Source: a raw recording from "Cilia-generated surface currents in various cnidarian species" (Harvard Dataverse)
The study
The authors filmed live cnidarians of many groups (corals, anemones, corallimorpharians, zoanthids, octocorals, hydrozoans, scyphozoans, cubozoans and a staurozoan) after applying a concentrated suspension of fluorescent beads, to trace any water movement along the body surface and study the possible role of cilia. There are usually three specimens or colonies per species, with no recorded treatments or controls.

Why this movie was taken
It is one of three Hydractinia recordings in this cross-species survey. Hydractinia is a hydroid whose polyps rise from an encrusting mat. Beads are 1-5 µm; when they were applied is not recorded. This is magnified colour video under red fluorescence lighting: beads are bright dots, clumps or clouds, and discs when out of focus. No tissue stain is recorded and cilia are not labelled. Orientation and scale are unknown, and glow enlarges beads. The excerpt, chosen for a steady view, covers 23.0-43.0 s of a 201 s video: 300 frames, 0.0667 s apart, one in two kept, margins cropped. Beads can also move by sinking, leftover flow or the animal's movements, and can stick in mucus; whole-view shifts and focus or brightness changes can come from the camera or operator.

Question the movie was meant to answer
Do beads move along or near the animal's surface, and if so, where, in what direction and how steadily?

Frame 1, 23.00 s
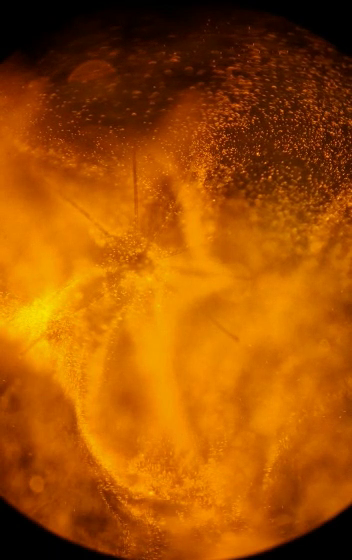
This is a living Hydractinia colony, in which polyps rise from a shared mat of tissue and stolons. Feeding polyps normally carry tentacles around a mouth cone, and stinging cells in the tentacles seize prey. Each polyp has two epithelia, whose contractile cells bend and shorten it. In hydroids generally, flagellated gastrodermal cells and muscular pumping move fluid inside the shared gut. The outer epithelium is not known for the strong ciliary currents seen in many corals and anemones, so beads test whether it moves water at all.

Several thin, dark, nearly straight processes radiate from a bead-speckled centre, probably a feeding polyp with its tentacles spread around the mouth region; if so, it is relaxed rather than contracted. Soft, glowing folds below it may be other polyps or mat, but bead haze hides their limits. Beads line a long curved margin below the polyp, so they have probably settled on or stuck to tissue or mucus there, while many separate beads lie over the darker area beyond the tentacles, in water or on a surface.

One frame shows where beads are, not whether they travel. Ciliary transport would predict sustained, directed movement along the tissue; sinking, leftover flow or polyp bending could also move them.

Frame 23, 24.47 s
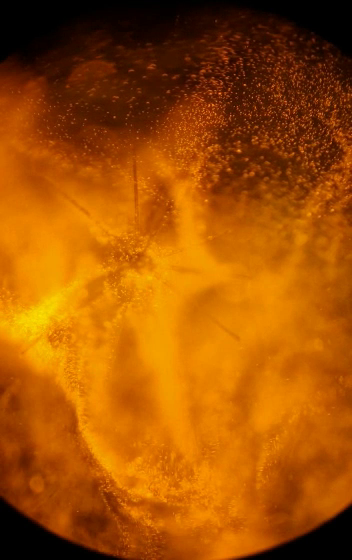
The water beyond the tentacles is moving while the polyp holds still. One bright bead in the suspended cloud slides toward the polyp's side of the field at a nearly even pace, and many neighbours shift with it. The straight tentacles barely change position over the same 1.5 s, so neither a camera shift nor polyp bending explains the drift. Those beads are therefore mostly in water, settling a question left open in the first note.

The beads speckling the presumed mouth region largely keep their arrangement, consistent with beads held on tissue or in mucus. Those lining the curved margin move only slightly, but the bead field at the lower end of the tissue already creeps inward and toward that end, at roughly a tenth of the outer water's speed. Whether these beads slide on tissue or mucus, or drift in slow water just above it, cannot be told yet. No bead train can be followed along a tentacle.

The steady drift, spread across open water, probably reflects leftover flow or convection. Sinking remains possible because orientation is unknown, and cilia elsewhere on the colony cannot be excluded. The polyp shows no visible contraction, so its contractile epithelia are probably relaxed.

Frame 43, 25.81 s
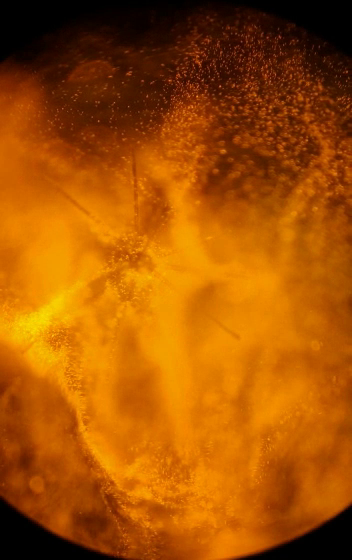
The water continues its slow drift past a resting polyp. The bright bead followed earlier moves on at nearly the same pace toward the polyp's side of the field, and a bead-free gap farther out shifts the same way, so the suspended cloud travels largely as a body of water. By contrast, a bead apparently lying on one of the side tentacles stays put. It is probably stuck to the epithelium or its mucus, and it gives no sign of surface transport there.

The edge of the lower tissue behaves differently. Beads along the curved margin creep by very little, while those in the bead field at its lower end keep sliding inward and toward that end, all the same way. They are therefore not simply stuck, although their pace is only about a tenth of the outer water's.

Many suspended beads soften into discs as they drift, possibly because the flow also carries them in depth. One side tentacle fades too, so a small focus change could contribute.

The steady pace argues against a momentary disturbance, but still fits leftover flow or convection. The polyp does not visibly contract, making muscular pumping of this water unlikely.

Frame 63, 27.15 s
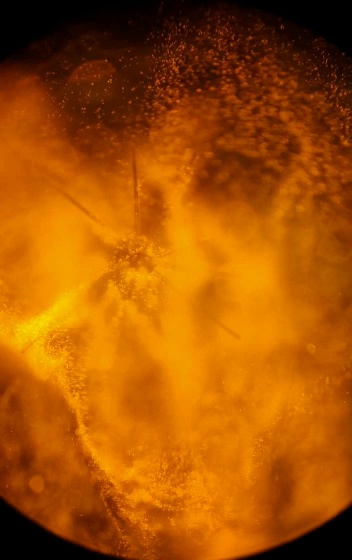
The water keeps carrying suspended beads slowly and evenly toward the polyp's side of the field, but not all at one speed. Beads on the outer rim of the sparse gap shift clearly farther than a distinct bead on its inner side, nearer the tentacles. Drag from the colony may be slowing adjacent water, although the beads could also lie at different depths. Flow driven by surface cilia would more simply be quickest beside the tissue, so this pattern leans toward leftover flow or convection without excluding cilia.

The polyp stays relaxed: its tentacles hold their positions, and beads over the mouth region largely keep their arrangement. Along the lower curved margin, however, beads now move visibly along the edge toward its lower end, at about a tenth of the outer water's speed, and the bead field there moves with them. This is directed travel close to the colony, but nothing yet shows whether tissue, mucus or water carries it.

The last note's idea of flow in depth now looks weaker, because a stationary tentacle sharpens toward its base while the suspended beads blur further, pointing to a focus change.

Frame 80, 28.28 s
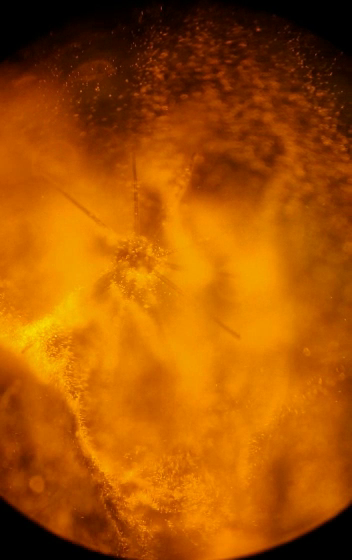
The water keeps drifting past the resting polyp, and its slower movement near the tentacles now has a likely cause. At the inner edge of the sparse gap, a thin, straight process carrying a row of beads has become distinct, probably another extended tentacle. Its beads barely move, so they are probably stuck to the epithelium or its mucus. A blurred bead just outside it creeps toward it, while the gap's outer rim advances roughly twice as far, so the gap narrows. This supports the earlier suggestion of drag around a stationary tentacle, although a difference in depth could still contribute.

A tentacle on the opposite side can now be traced closer to the mouth region without its tip moving, so sharper focus explains this better than extension. Beads around the mouth show no sustained travel, but those along the curved margin keep sliding slowly toward its lower end. The polyp is probably still relaxed. The open-water drift still looks more like leftover flow or convection; the margin's slower stream could share that cause, or be sinking, mucus or ciliary transport.

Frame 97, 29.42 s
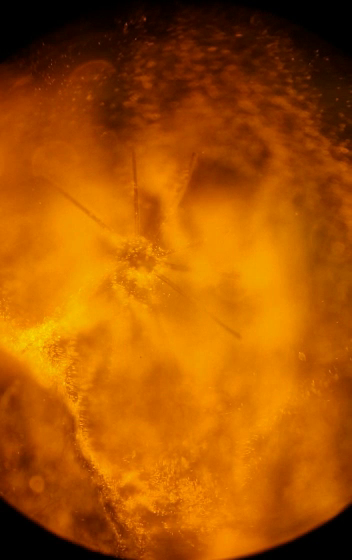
The water's drift is now drawing the back edge of the bead patch past the colony. Just behind the densest suspended beads, a clearer zone spreads inward, while leading beads continue toward the polyp's side of the field. This suggests that a finite patch of the applied suspension is moving with the water, so leftover flow or convection remains the simplest explanation. A few beads beside the lower tissue creep the same general way, but more slowly, which fits drag near the colony or a different depth.

The extended tentacle beside the gap sharpens without moving, while its row of beads shifts slightly off its axis and blurs. The last note was therefore probably too confident that these beads were stuck: at least some seem to be suspended at another depth.

The other tentacles hold their positions, and beads at the mouth region show no sustained travel. Along the curved margin the beads continue to slide toward its lower end, and beads of the lower field approach the same end from the other side, so the two streams converge. The polyp remains uncontracted, with no transport apparent along its tentacles.

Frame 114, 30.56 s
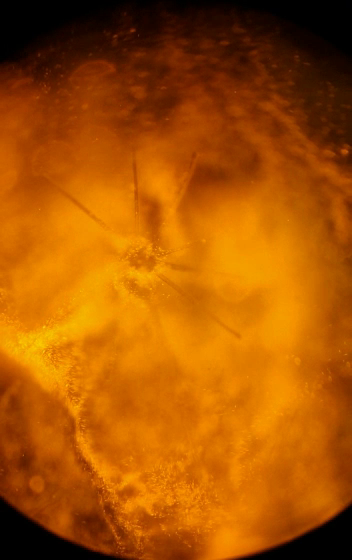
The polyp keeps its tentacles spread and still, and they now appear to lie at several depths. On the side facing the lower tissue's far edge, two more thin processes become visible beside the mouth region. They sharpen in place rather than growing outward, while suspended beads and the inner part of a neighbouring tentacle blur, so shifting focus explains their appearance better than extension. In *Hydractinia* feeding polyps generally, tentacles sit in closely set whorls and can be held at different angles, which probably accounts for this layered array. Such a spread would sample more water for prey.

One newly visible tentacle carries bright beads, including one at its tip that holds its place once in focus, so these beads are probably stuck to its epithelium or mucus.

Outside the tentacles, the rim of the darker gap continues inward, but the outer water is now slower than at the start by about a quarter and has gained a drift toward the lower tissue. It passes a polyp showing neither contraction nor bead transport along its tentacles, while the bead layer on the lower margin goes on sliding toward its lower end.

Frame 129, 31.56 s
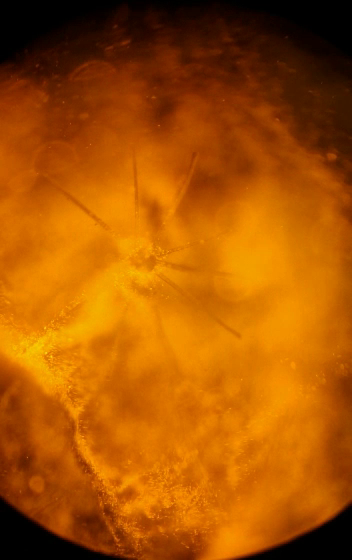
The polyp is holding a longer, fuller tentacle spread than it first seemed, with no visible contraction. The beaded tentacle beside the mouth region now continues past the bright bead I placed at its tip, so that bead sits partway along it. The bead has stayed put while the rest of the tentacle came into view, so focus explains the added length better than growth. It also remains poor evidence for surface transport: a tentacle surface moving beads should have shifted it. Faint processes on the mouth region's lower side suggest that tentacles may surround it, as in feeding polyps generally.

The outer water no longer moves straight inward: its beads also drift toward the lower tissue, at about half their inward rate. A small bead nearer the tentacles travels at perhaps two-thirds the speed of a bright rim bead and on a steeper path. The whole current therefore seems to be slowing and swinging round as its first sideways push fades, with sinking or a different depth also possible. Either way, this bead is travelling in water, not visibly along epithelium.

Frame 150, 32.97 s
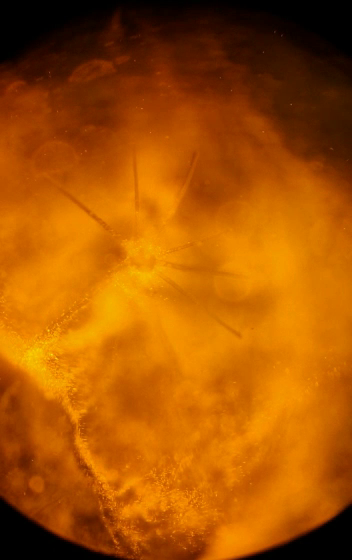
The water moves together past the resting polyp, with a speed gradient that fits drag from its spread tentacles. Beads at the cloud's outer rim and nearer the tentacle tips drift in about the same oblique direction, inward and toward the lower tissue, so no local deflection around the colony is needed. A bead just beyond the tips covers little more than half the distance of a rim bead, and one a little farther out travels at an intermediate speed. Depth could still contribute, but surface cilia should more simply speed up the nearest water.

A thin, dark, straight process can now be made out between the mouth region and the glowing lower folds. It lines up with a free end visible among the glow since the start, so it is probably another tentacle coming into focus. A few beads along it hold still, but most slide across it toward the lower margin instead of along its length, so they are probably passing at another depth.

The dark spot at the mouth region fades as nearby beads blur, so focus or passing haze explains it better than mouth movement. The tentacles stay outstretched, with no contraction.

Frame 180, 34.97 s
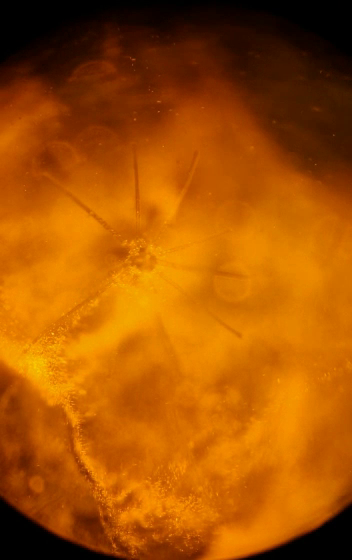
The water's sideways drift abruptly falters and, above the upright tentacles, reverses. Outer-cloud beads lose most of their inward motion between about 33.5 and 34.7 s, while beads just beyond the upright tentacles stop at about 34.2 s and then move back outward. All keep going toward the lower tissue meanwhile, though those beside the tentacles do so at only about half the outer pace. The tentacles and the beads at the mouth do not jump with the water, so neither a camera shift nor a contraction of this polyp explains it. A change this quick across open water is more likely a disturbance from outside, superimposed on a slower convection or sinking; nothing visible identifies its source.

The tentacles still show no transport. A bead near the base of one upright tentacle stays put while the water beads travel, so it is probably stuck to epithelium or mucus. Beads on the lower margin keep sliding toward its lower end with little interruption, so that stream does not depend on the sideways current. Dark spots return among the sharpening beads at the mouth region, supporting a focus effect over mouth movement. The line toward the lower folds now resolves along its length, supporting a tentacle.

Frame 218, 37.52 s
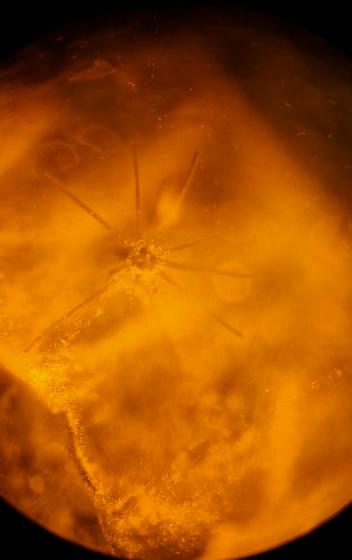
The polyp keeps its tentacles outstretched while the water's sideways drift recovers. Beads above the upright tentacles, still moving outward as this interval opens, turn inward again by about 36 s, and outer beads regain most of their inward speed by 37 s. Their drift toward the lower tissue hardly changes throughout, so a short-lived sideways disturbance over a steadier convection or sinking fits better than a lasting loss of flow. The haze's trailing edge slides inward and toward the lower tissue, leaving clearer water behind. Beads near the lower tissue's far side keep moving inward and downslope toward the lower end, where they meet the stream sliding along the curved margin.

The dark process toward the lower folds now runs straight to a distinct free end, so it is very probably a tentacle. Several side tentacles can also be followed almost to the mouth region, sharpening without lengthening. Beads still surround its dark centre, and others near one tentacle's base and another's tip stay put. Beads there are probably held on epithelium or mucus, with no visible contraction or surface transport along the tentacles.

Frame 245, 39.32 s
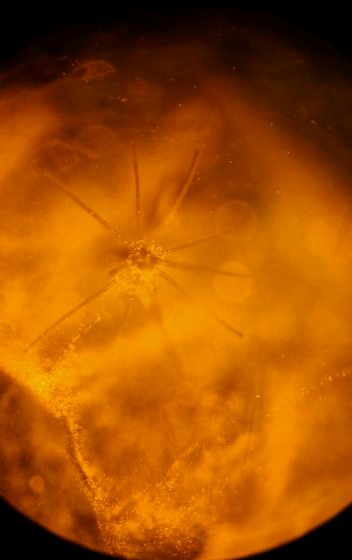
The water carries beads past the resting polyp at an almost constant pace again, its sideways motion restored after the disturbance near 35 s. A bead in the outer cloud travels inward and toward the lower tissue in nearly equal steps over 1.8 s. One beyond the upright tentacles takes a similar oblique path at about three-quarters that speed. Because the same beads can be followed losing and regaining their sideways drift, the current was interrupted briefly and had not decayed away; differences in depth alone would not do this. Slower water nearer the polyp again fits drag, without favouring surface cilia.

The bright haze beside one upright tentacle gradually thins, exposing more of its base, while the middle of a lower side tentacle becomes obscured. Their tips stay put, so passing haze or focus explains this better than movement. Faint processes below the mouth region reappear, supporting a tentacle ring. Beads around the mouth show no sustained travel, and there is no contraction. On the lower margin the bead layer keeps sliding toward its lower end.

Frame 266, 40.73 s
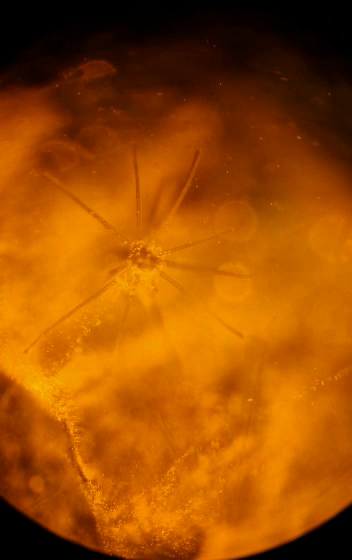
The water slows near the polyp, whose tentacles and mouth region still move no beads along their surface. Three rim beads advance in small, nearly equal steps, inward and toward the lower tissue. One nearer the upright tentacles covers about half that distance on a steeper path. A few small beads beside the outermost upright tentacle move about as slowly, toward the lower tissue, but the tentacle slants away from their path. They are therefore probably passing it in water, not riding its epithelium. This again suits drag around the polyp, although differences in depth remain possible.

Direction also varies around the colony. A bright bead above the lower tissue's far side moves mostly inward, while beads along the curved margin slide along it from the opposite side; both streams run toward the margin's lower end and converge there. Uniform sinking alone would not produce these differing paths, but a settling bead layer draining down a slope, or convection drawing water toward one place, could.

The lower side tentacle's hidden middle returns while its tip stays put, supporting passing haze or focus. Beads around the mouth keep their arrangement, with no contraction.

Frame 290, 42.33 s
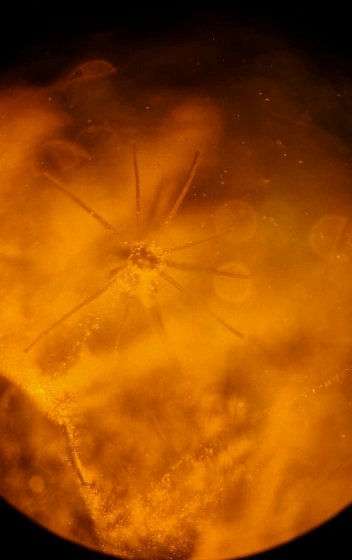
The polyp rests in a slow current that moves around it, with no sign that its tentacles drive the flow. A bead at the cloud's outer rim keeps travelling obliquely, inward and toward the lower tissue, in nearly equal steps over 1.6 s. A bead midway in covers roughly four-fifths of that distance. Beads just outside the outermost upright tentacle cover under half, moving mainly toward the lower tissue. This speed gradient again suits drag from the colony, though depth could mimic it, while surface cilia should more simply speed the nearest water.

Haze thins below the mouth region, so processes there stand out better without growing. The tentacles hold their spread, and beads around the mouth show no sustained travel. Those along the curved margin do: they keep sliding toward its lower end, having covered in the excerpt so far roughly a third of a long tentacle's length.

So far, then, directed movement is clear both in the open water and, much more slowly, along the lower margin, but not on the tentacles or around the mouth. The margin stream gathered pace as the water's drift toward the lower tissue grew, which favours a shared cause such as sinking or convection; ciliary flow or mucus transport there cannot be excluded.

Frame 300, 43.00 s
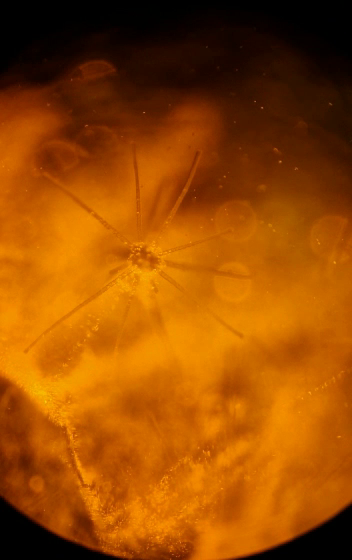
The water keeps streaming slowly past a polyp that shows no change in posture, but this last 0.67 s bears on why speeds differ. Outer-cloud beads advance in nearly even steps, inward and toward the lower tissue, while two small ones beside the outermost upright tentacle cover roughly a quarter to half as much, mainly toward the lower tissue. That again fits drag.

However, an elongated, softer clump and a sharp bead close beside it in view move toward the lower tissue at about the same pace, while the bead shifts roughly three times as far inward. They probably lie at different depths, with the sideways current changing between layers, although tumbling of the clump could contribute. Depth therefore deserves more weight than I gave it, and slow beads near the polyp cannot be put down to drag alone. The motion the two share could be convection or sinking.

The tentacle tips and the beads around the mouth hold their places, so transport along them remains undetected, while the bead layer on the lower margin still creeps toward its lower end.

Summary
A *Hydractinia* feeding polyp generally waits for prey with tentacles densely packed with stinging cells (PMC12464821). Here a probable feeding polyp kept its tentacles spread for 20 s without visibly contracting; they shifted sideways by only a few per cent of their length, mostly before 35 s, which could be focus or a slight lean. More tentacles appeared between 27 and 39 s with their tips nearly fixed, so shifting focus and thinning haze revealed them; by 43 s about nine formed a ring around a bead-covered centre.

The water moved throughout, but not steadily. The dense bead cloud of 23 s drifted almost straight inward, showed its trailing edge by 29.4 s and left mostly scattered beads by 39 s. Meanwhile the current slowed and swung toward the lower tissue: outer beads lost about half their inward speed. Near 34-35 s the sideways drift faltered, and above the upright tentacles it briefly reversed, then recovered by about 37 s, while the drift toward the lower tissue went on. The tentacles did not jump with it. Water was generally slower near the tentacles, through drag, depth or both.

Along the curved lower margin a bead layer slid toward its lower end for the whole excerpt, joined there by beads converging from the far side.

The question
Partly answered. Beads clearly move near the animal. In open water they travel first inward, then obliquely toward the lower tissue, with one brief sideways disturbance, at up to about a sixth of a long tentacle's length per second. Along the lower margin individual beads move in one direction, almost without interruption, at roughly a tenth of the early water speed, rising to about 2% of a long tentacle's length per second. On the tentacles I found no directed transport: some beads stayed put for 10 s or more while others passed in the water. Most beads around the mouth also held their places, especially after 38 s; before that, haze and focus changed the pattern. The margin stream is close to the colony, but whether it runs on tissue, on mucus or in water just above is not shown. Residual flow or convection with sinking remains likeliest overall; ciliary or mucus transport cannot be excluded, and there is no bead-free control or scale.

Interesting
1. The lower bead layer slides and converges on one place while the tentacles hold still. It speeds up as the sideways current weakens and as the drift toward the lower tissue grows, so it is not simply dragged by the first current. A settling bead suspension draining downslope, convection, or a mucus sheet could do this. I am sure of the movement and unsure of its cause. Filming with the dish turned, neutrally buoyant beads and a ciliary blocker would separate these.

2. The tentacles show no visible capture or withdrawal despite bead contact. In a sea anemone, touch alone caused little or no stinging-cell discharge unless prey extract was also present (PMC7250568), and in *Hydra* both chemical and mechanical cues regulate discharge (PMC3329406), so inert beads may be inadequate stimuli. The lack of response is fairly clear; the reason is a guess, since beads were added before the excerpt. Compare plain beads, prey-extract-coated beads and brine shrimp.

3. Beads persist around the mouth region and at points along tentacles, suggesting local adhesion by mucus or stinging-cell surfaces. Confidence is moderate for tentacles and lower for the mouth, where suspended beads overlap. Rinse with bead-free water, then map the remaining beads against mucus and nematocyst stains.

